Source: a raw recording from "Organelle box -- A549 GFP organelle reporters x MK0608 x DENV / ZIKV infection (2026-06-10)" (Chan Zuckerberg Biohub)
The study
Live A549 human lung adenocarcinoma cells, each well carrying one GFP organelle marker and one mCherry virus reporter, were left uninfected or infected with dengue or Zika virus, with MK-0608 (an inhibitor of viral genome replication) or DMSO vehicle, and imaged every 6 h on a spinning-disk confocal.

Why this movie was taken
It is one of 16 fields of well D2 (dengue virus plus 30 uM MK-0608) in a collection that crosses infection with drug; it was not chosen for what it shows. Comparison movies are infected with DMSO (C2), uninfected with DMSO (08) and uninfected with MK-0608 (09). Top left: GFP-TOMM20, mitochondrial outer membrane (maximum projection, perhaps not the full cell depth). Top right: label-free phase, one plane. Bottom left: mCherry pAL40, dengue infection sensor; from general knowledge, such sensors are anchored in the endoplasmic reticulum and enter the nucleus when cut by the viral protease. Bottom right: merge, GFP green, mCherry magenta. Four frames at 0, 6, 12 and 18 h after the first; filming began a few hours after virus addition (exact time and dose not given). 0.352 µm per pixel; gamma 0.7, fixed contrast, bright parts may saturate; no bleaching, drift or focus correction. Cells may move, divide or detach unseen between frames.

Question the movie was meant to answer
With dengue virus and MK-0608 present, do the sensor's distribution, the mitochondria or the cells' shape and number change over 18 h, and if so, how and in which cells?

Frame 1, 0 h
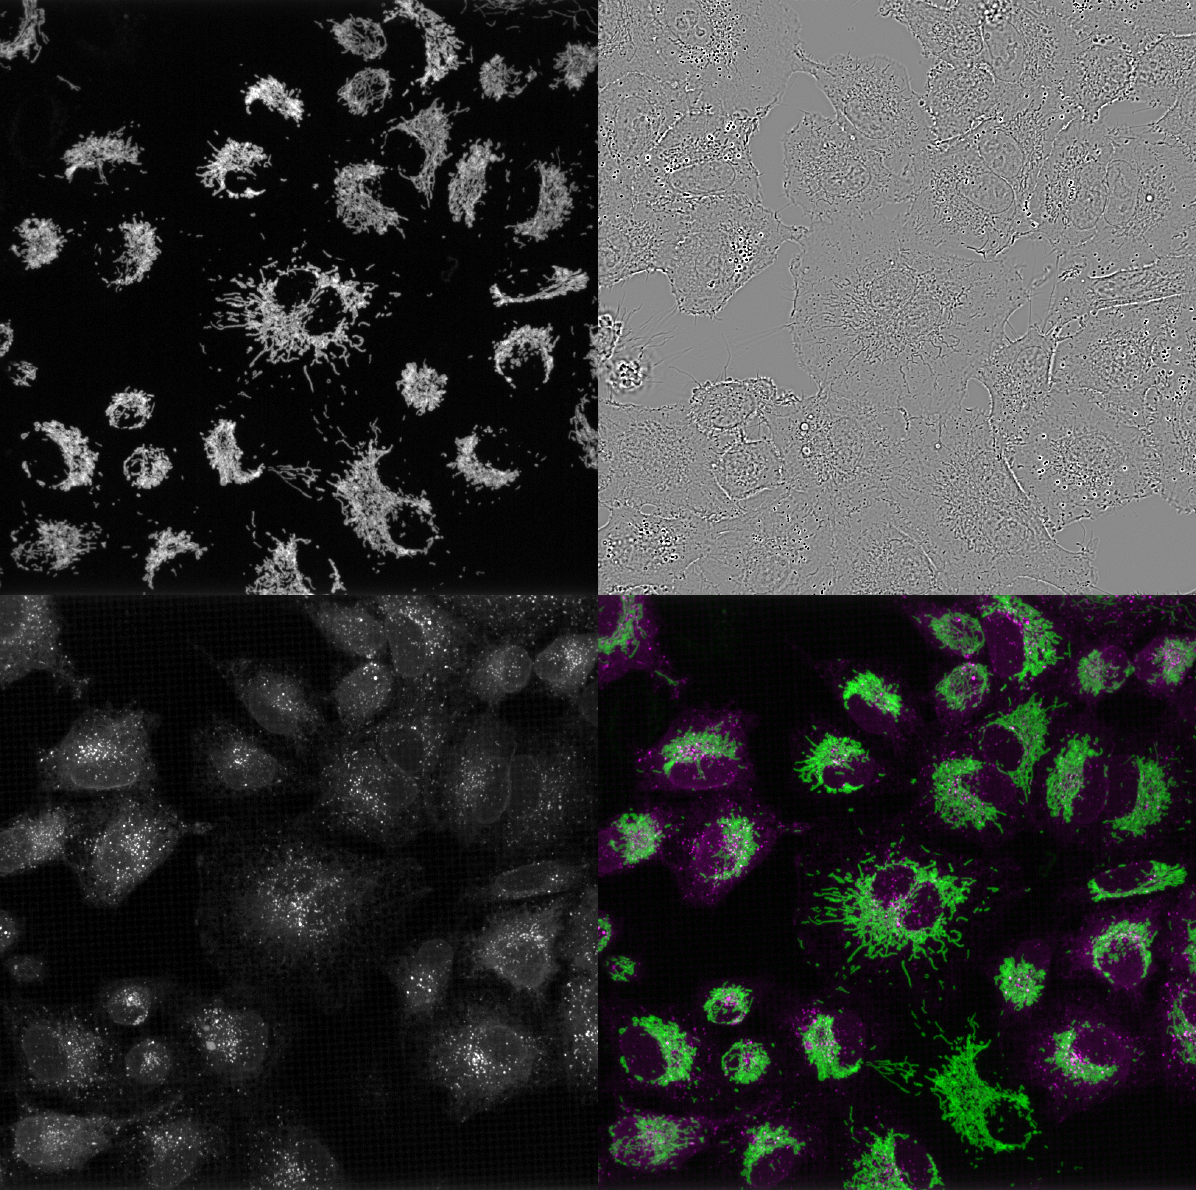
These A549 cells are flat lung epithelial cells reporting on two systems. GFP-TOMM20 marks the mitochondrial outer membrane, whose network is shaped by fusion, fission and transport along microtubules. The mCherry sensor is probably anchored in the ER until dengue's NS2B-NS3 protease cuts it, freeing mCherry to enter the nucleus. MK-0608, a nucleoside analogue, is known to stop the viral polymerase. Incoming RNA can still be translated, but without genome copying little protease should accumulate, so lasting nuclear mCherry would suggest replication escaping the drug.

At this point most cells look healthy: they are spread and touching neighbours, with filamentous mitochondria packed in a crescent beside the nucleus. A very large cell with two nuclei sends mitochondria outward in all directions. Two small, compact neighbours may be recent daughters, and a rounded cell trailing thin retraction fibres is dividing, detaching or dying.

The sensor is spread diffusely, with bright puncta near the nucleus, possibly mCherry persisting in lysosomes. Several nuclei carry a weak signal, but none stands out strongly above its cytoplasm, so there is no clear sign of cleavage; some of that haze may come from cytoplasm above or below. One cell rich in mitochondria shows almost no sensor and so cannot report infection.

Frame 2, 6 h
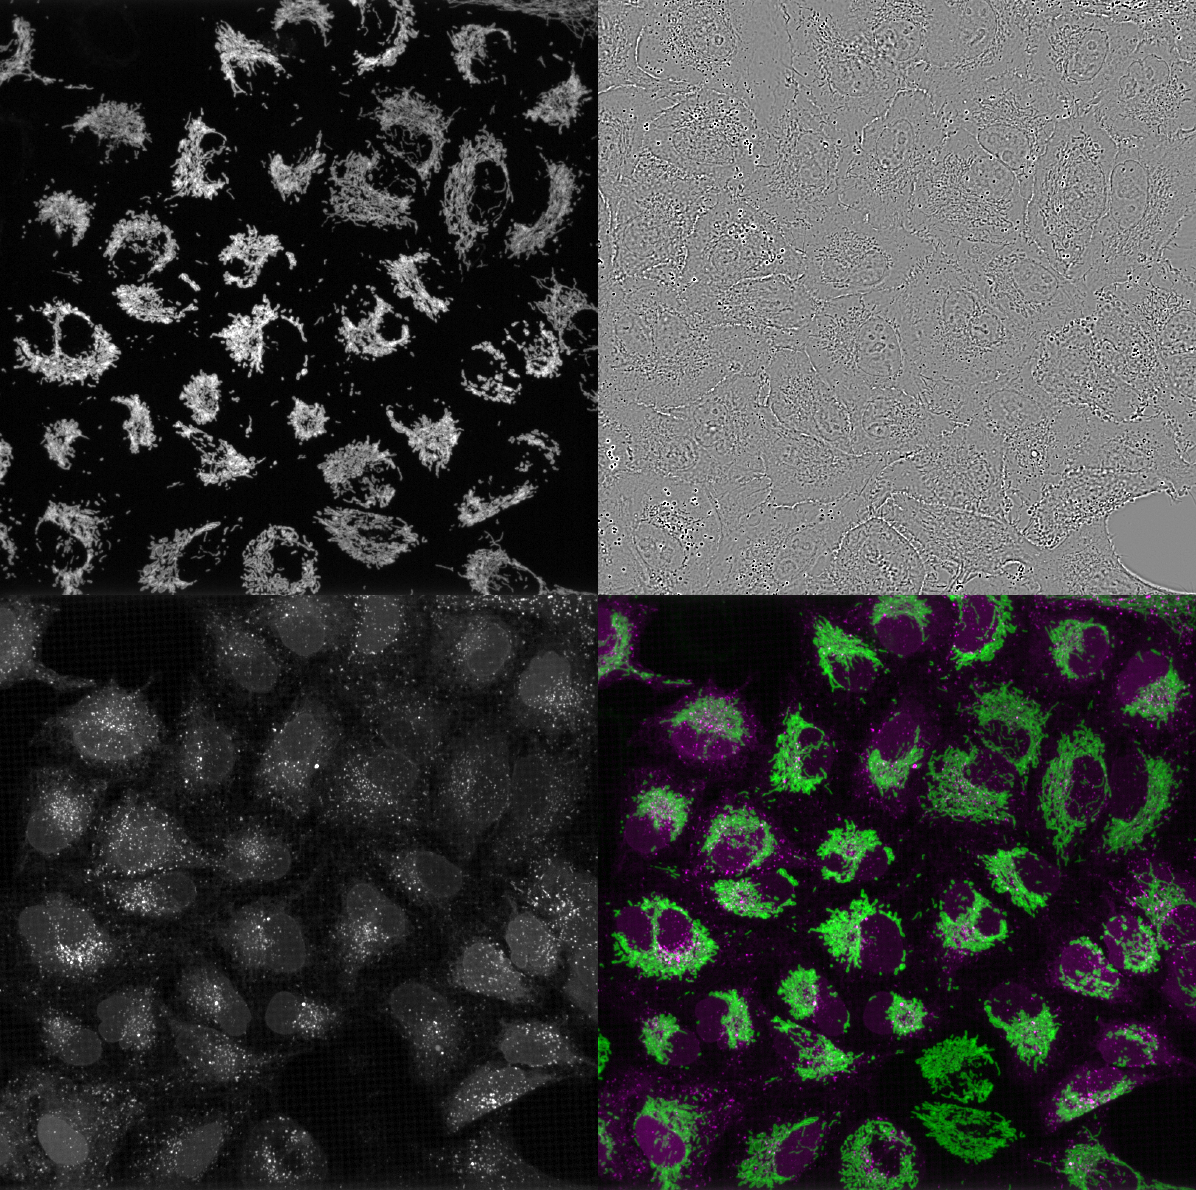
The culture has kept growing and spreading: more cells now share the field, most gaps have closed into a near-continuous sheet, and only one clear opening remains. The sensor-negative cell acts as a lineage tag: two adjacent cells lacking sensor now lie near where it was, probably its daughters. Another cell is probably in mitosis, because its mitochondria ring a cleared centre where the sensor is also dimmer, as expected while the sensor is still ER-anchored and kept off the chromosomes. The giant cell is most likely the one that still has two nuclei near its old place; its radiating mitochondria have drawn in to a compact cap beside them. The rounded cell with retraction fibres is gone, fate unknown.

Sensor mCherry now sits slightly above the surrounding cytoplasm in many nuclei, about a quarter brighter than at 0 h, and clearly so in one cell. Uninfected cells, with or without MK-0608, show no such general filling at this time, while many nuclei in infected cells without the drug are already about 2.5 times brighter than those here. A little viral protease, perhaps made from incoming genomes or early copies, is therefore the likeliest source, with MK-0608 apparently holding it down; each condition is only one well.

Mitochondria remain mostly filamentous and perinuclear. A pair near the opening has shorter, clumped ones, perhaps after recent division, so there is no general fragmentation.

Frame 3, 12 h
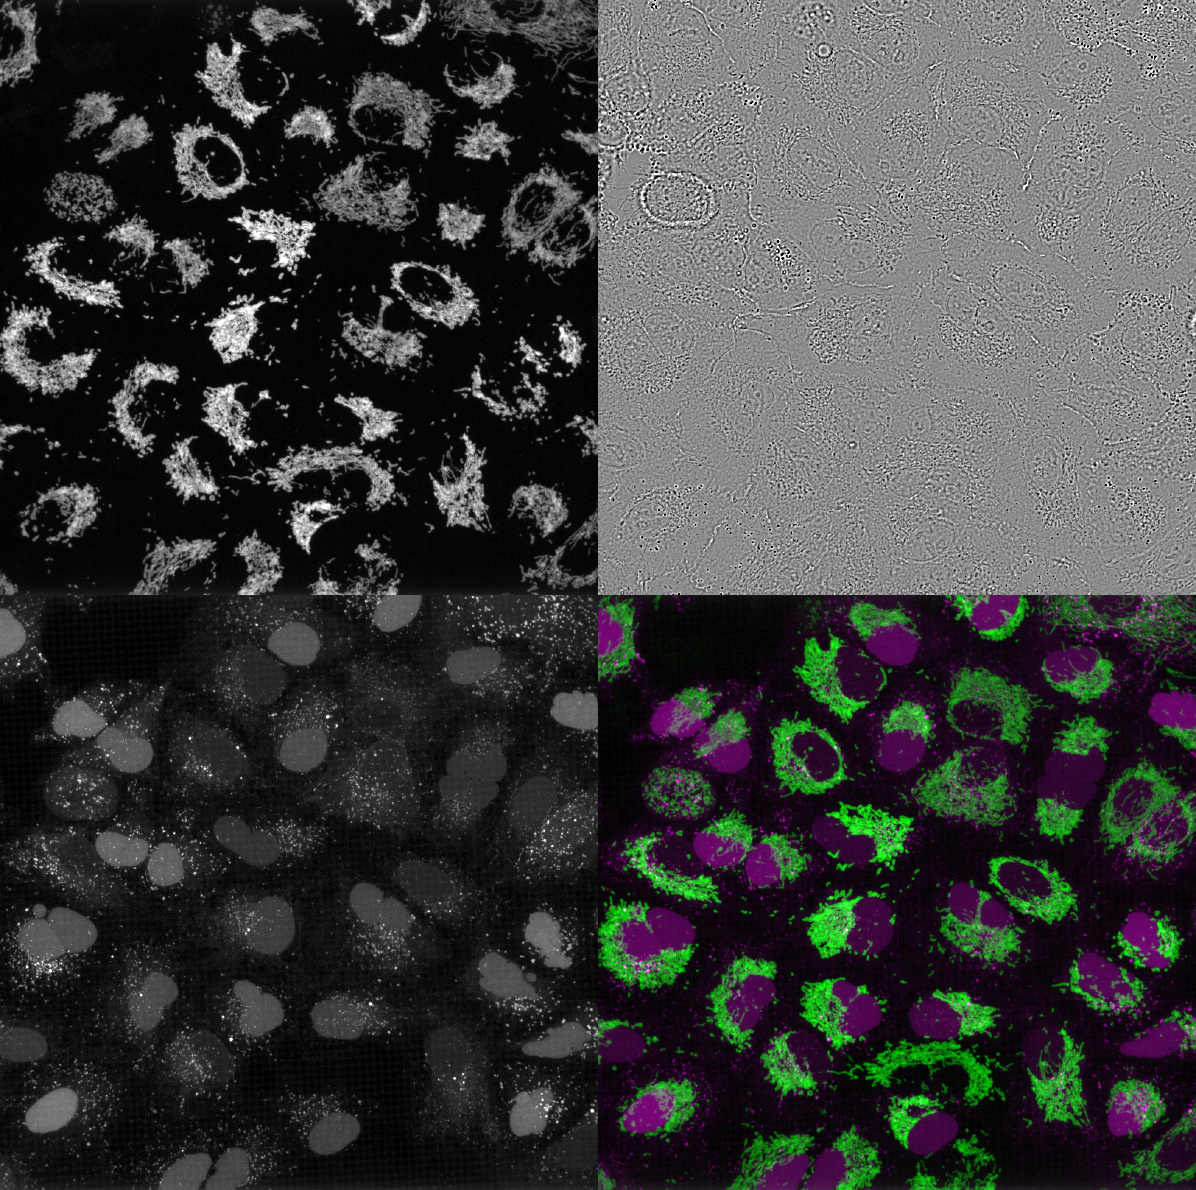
The sensor has moved decisively into the nucleus in most of the cells that carry it: the typical nucleus is about twice as bright as at 6 h and stands sharply above a fainter cytoplasm, while the cytoplasmic puncta persist. Dengue protease freeing mCherry is now the best explanation, because uninfected cells, with or without MK-0608, keep no such nuclear signal at this time; drug-independent cleavage or free mCherry would have appeared there too. Infected cells without the drug had reached this stage about 6 h earlier, so viral protein production here seems delayed by MK-0608 rather than prevented. Whether it comes from incoming genomes or escaping replication is not shown. Neighbours differ: several large cells keep dim nuclei, and the sensor-negative cells stay dark.

The cells still divide. One rounded cell has short mitochondria scattered throughout, fitting mitosis, and mCherry fills it right through the middle, unlike the ring of sensor in the probable mitosis at 6 h; part of the mCherry is now soluble. Two close pairs with small, similarly bright nuclei are probably new daughters. The large opening has closed.

Some nuclei look lobed or have small satellite bodies, though overlap could explain some, and at least two cells with paired nuclei were already binucleate at 6 h. Outside the rounded cell, mitochondria stay mostly filamentous and perinuclear, so sensor relocation has occurred without general fragmentation.

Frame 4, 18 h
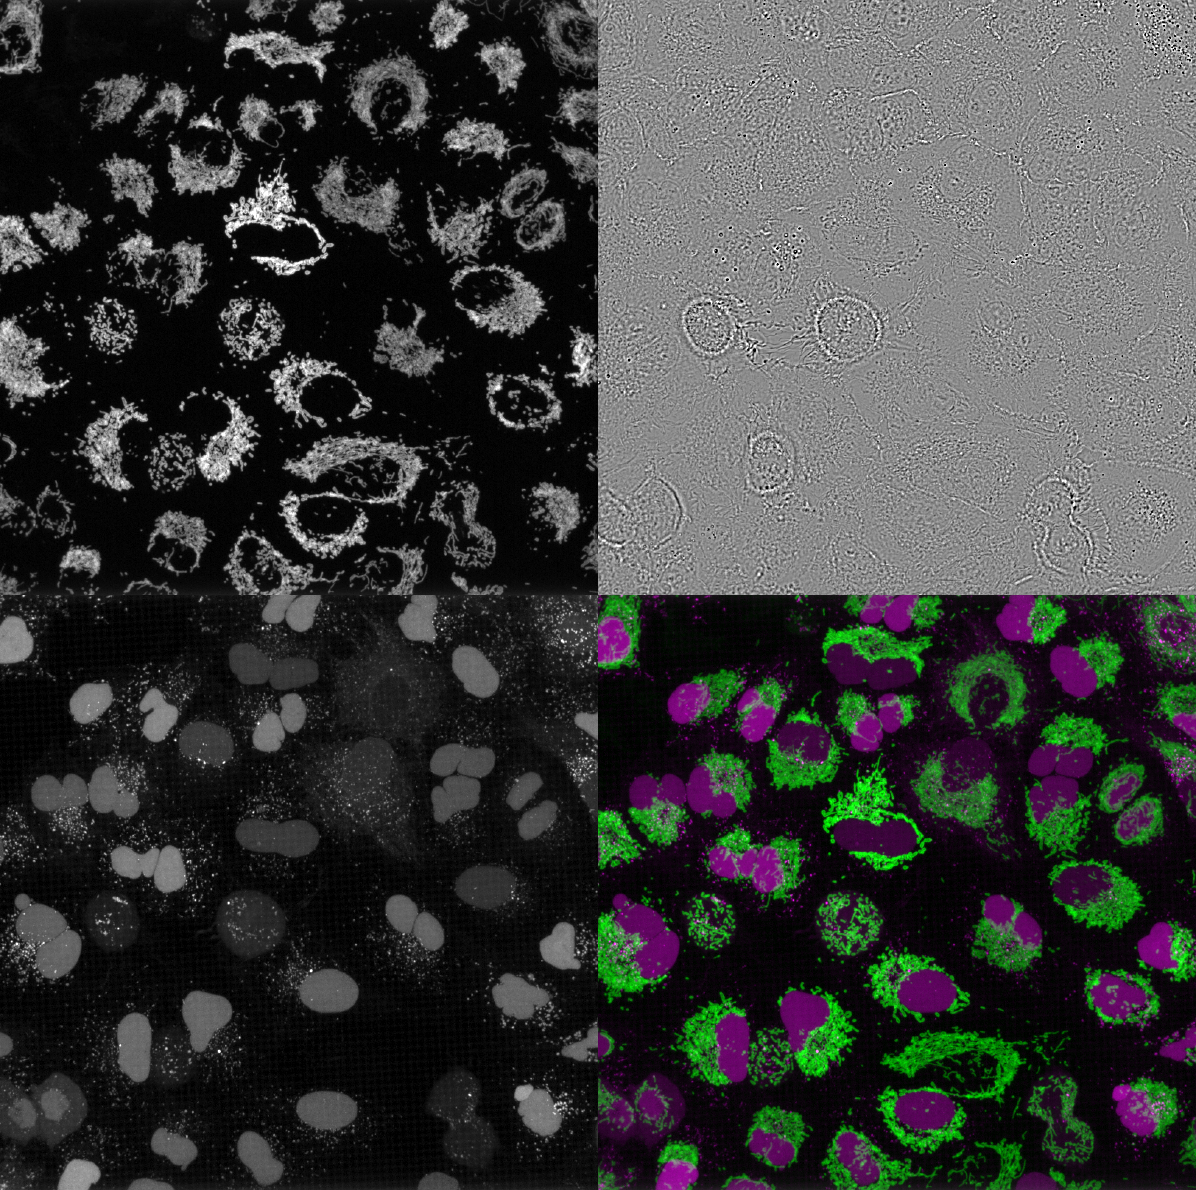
Freed mCherry is still accumulating: the typical nucleus is well over half again as bright as at 12 h, and most nuclei that were dim then have now filled, leaving only a few large cells with a mainly cytoplasmic sensor. Uninfected cells, with or without MK-0608, still show no such shift, so this needs infection, and viral protease working despite the drug explains it best. Division tests what the mCherry is. Three rounded cells with short, dispersed mitochondria and one dumbbell-shaped cell in cytokinesis carry it evenly throughout, as soluble mCherry would once the nuclear envelope opens; mitotic cells in the uninfected, drug-treated well instead show a ring of sensor around a dark centre. A still-rounded pair shows brighter centres, probably re-import into reforming nuclei, and two small neighbouring cells with matching nuclei are probably new daughters.

Proliferation therefore continues with virus and drug present. Many cells now have lobed or closely paired nuclei, making overlap a weaker explanation. Some are older binucleate cells, including probably the giant cell of 0 h, but lobing is also marked in infected cells without the drug, so MK-0608 is not required for it; faulty division or virus-driven distortion are possible.

Mitochondria in several interphase cells look shorter and thicker, most clearly in one with a dim, elongated nucleus, while the sensor-negative cell keeps long filaments. Uninfected cells include similar shapes, and the change does not track nuclear mCherry, so it cannot be credited to infection or drug.

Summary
These A549 cells carry GFP-TOMM20 on the mitochondrial outer membrane and an mCherry sensor, probably ER-anchored, that should release mCherry to the nucleus when dengue protease cuts it. MK-0608 should limit that protease by blocking genome copying.

At 0 h the sensor was diffuse and punctate, with weak nuclei, and most mitochondria were filamentous beside the nucleus. At 6 h nuclei filled slightly and the sheet had nearly closed. By 12 h most sensor-carrying nuclei stood well above their cytoplasm at about twice their 6 h brightness, and by 18 h they were brighter again, by about two thirds, with few dim nuclei left. Perinuclear puncta persisted, and a few large cells stayed mainly cytoplasmic.

A probable mitosis at 6 h kept the sensor out of its centre, whereas rounded cells at 12 and 18 h carried mCherry throughout, as a soluble protein would after the nuclear envelope opens. Cells kept dividing: by eye, about 30 became nearly 50, although migration may contribute. Many nuclei were lobed or paired by 12–18 h, some of them in cells already binucleate earlier. No widespread loss of cells was visible.

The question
Yes for the sensor and cell number; not convincingly for the mitochondria. The sensor moved to the nucleus slightly at 6 h, then in most sensor-carrying cells at 12 h and more at 18 h. Uninfected fields, with or without MK-0608, showed no such shift over 18 h, so it depends on infection, and dengue protease is the best explanation. A comparable dengue reporter entered nuclei from about 8 h after infection and kept rising, but not in mock-infected cells (PMC9640912). Infected cells without the drug reached a similar nuclear signal about 6 h sooner, so MK-0608 appears to delay the viral signal without stopping it. A second field of the drug well and one of the vehicle well agree, but each condition is one well.

Mitochondria became compact in the giant cell by 6 h, and some cells had shorter, thicker ones at 18 h, but uninfected cells include similar shapes and nuclear mCherry did not predict them. In other work dengue protease cut mitofusins and impaired fusion in A549 cells (PMC4696832); this movie does not show that. The sheet closed, and nuclear shape became irregular. Snapshots at 6 h cannot show individual cleavage times.

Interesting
1. The drug slows the sensor but does not block it. Published EC50 values for this compound against flaviviruses are about 5–15 µM (PMC4862633), so 30 µM may leave some replication; translation of incoming genomes could also contribute. Confidence in the delay is moderate, in its source low. A dose series with NS3 and minus-strand RNA measured over time would separate these.

2. Many nuclei are lobed, paired or accompanied by small bodies at 12–18 h. Infected cells without the drug show marked lobing too, so the drug is not needed; a few uninfected nuclei are lobed, but without a filled nucleus they are harder to score. This could mean failed cytokinesis, chromosome missegregation or envelope distortion. I am fairly sure of the shapes, unsure of the cause. Staining DNA and lamin, and filming every 5–10 min across all four conditions, would test it.

3. A few large cells keep dim nuclei while neighbours brighten. They may lack infection, express less sensor or, being large, dilute freed mCherry; some may not have divided recently. Confidence in the difference is moderate to high, in any explanation low. Lineage tracking with NS3 and viral RNA staining would separate these.

